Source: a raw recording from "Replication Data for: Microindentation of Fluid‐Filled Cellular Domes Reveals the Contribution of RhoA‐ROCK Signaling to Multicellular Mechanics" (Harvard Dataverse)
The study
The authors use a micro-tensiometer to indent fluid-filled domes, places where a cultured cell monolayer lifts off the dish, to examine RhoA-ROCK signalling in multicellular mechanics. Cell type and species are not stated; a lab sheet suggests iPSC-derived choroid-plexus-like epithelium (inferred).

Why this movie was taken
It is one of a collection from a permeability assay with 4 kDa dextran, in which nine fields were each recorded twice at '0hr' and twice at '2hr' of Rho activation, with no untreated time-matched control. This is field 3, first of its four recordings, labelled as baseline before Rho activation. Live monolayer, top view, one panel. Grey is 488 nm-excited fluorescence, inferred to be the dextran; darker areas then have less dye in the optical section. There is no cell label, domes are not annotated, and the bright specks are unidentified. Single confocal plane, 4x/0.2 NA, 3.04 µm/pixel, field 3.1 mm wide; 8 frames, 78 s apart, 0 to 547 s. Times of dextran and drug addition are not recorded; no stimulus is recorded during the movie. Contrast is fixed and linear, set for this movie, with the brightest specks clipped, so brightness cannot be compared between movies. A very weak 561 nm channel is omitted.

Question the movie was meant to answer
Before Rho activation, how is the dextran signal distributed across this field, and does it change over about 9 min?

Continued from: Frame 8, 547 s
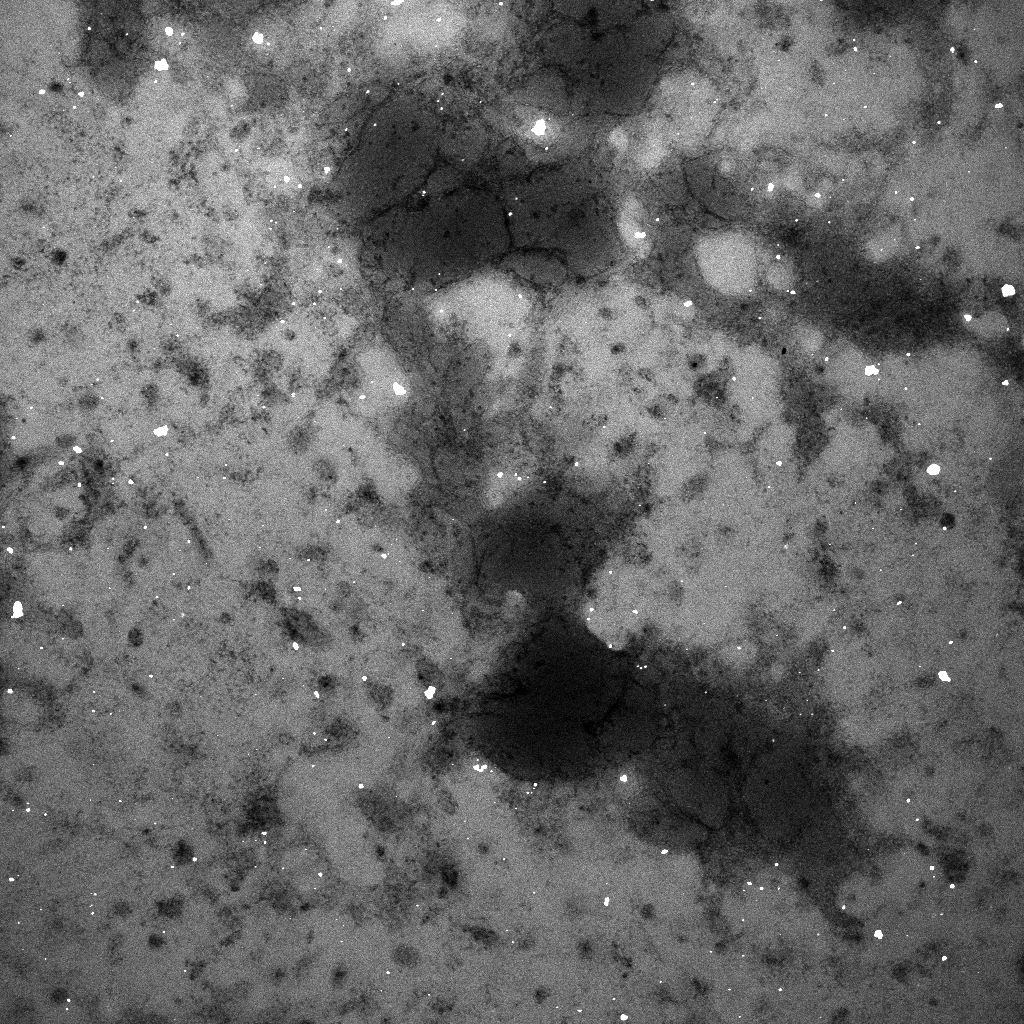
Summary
The epithelium separates fluid compartments: in epithelia generally, junctions restrict paracellular passage while ion transport draws in the water that can lift a sheet into domes. At 0 s the 4 kDa dextran was already uneven. Dye-poor lobes, probably domes but possibly thick tissue, lay beside rounded dextran-rich pockets and were crossed by branching seams. From 0 to 547 s none visibly filled, drained, spread or collapsed. An unobstructed gradient should have blurred over hundreds of micrometres by then, so cells probably maintain these borders. Such stability fits an intact barrier but does not exclude leakage over hours.

The medium moved meanwhile, mostly one way. Between 0 and 234 s the largest aggregate travelled at roughly 4-5 µm/s, slowing to about 3 µm/s by 313 s, and it was gone by 391 s. Tiny specks crept about 240 µm over the lower lobe during the recording, and by 391 s a clump had apparently passed onto an upper lobe, suggesting that medium covers both. In the last interval, 469-547 s, most large clumps in open regions moved at only 0.3-1 µm/s, while the tissue pattern stayed the same.

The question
Dextran signal fills most of the field but is low in several lobed territories, deepest in the central lobe, and high in pockets beside them. This pattern shows no clear change over about 9 min; only loose particles moved. The sampled lobes, pockets and open areas each changed by less than about 3% of the field's median signal, the total dark area by about 1%, and the borders measured by no more than about 3 µm. A second baseline field, field 7, was similarly steady over nine minutes, whereas its nominal 2 h recording showed one lobe smaller and paler, so a change of that size would have been noticed here. The movie answers the descriptive question clearly. It only partly answers the underlying one: without a cell label or depth information, it cannot show whether the lobes are sealed domes or solid tissue, and nine minutes cannot give a permeability or predict the 2 h result.

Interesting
1. The dye-poor lobes differ in depth of signal: the central one is darkest, its lower neighbour paler, and the seams are darker than most lobe interiors. Lobes may differ in height, with more dye above lower ones, or in leakiness, while folded cells exclude dye at seams. The differences are clear, their cause uncertain. Z-stacks with a membrane label would separate these.

2. Dextran-rich pockets repeatedly border dye-poor lobes. They may be hollows open to the medium, or domes whose barrier has failed. A clump that appeared in the narrow pocket by 391 s and then stayed slightly favours an open hollow, but it could have rested on a roof. I have low confidence in either. Depth imaging, or bleaching one pocket and timing its recovery, could decide.

3. Some clumps appear to be retained at tissue edges: one at the central lobe's lower rim was present throughout, and another arrived there by 156 s and stayed. Retention is not always lasting, because a clump at the upper lobes' rim stayed nearly still until 156 s and then moved off. Surface adhesion or trapping by relief could explain this; confidence is moderate for retention, low for cause. Inert and coated beads, with gentle washing, would test it.

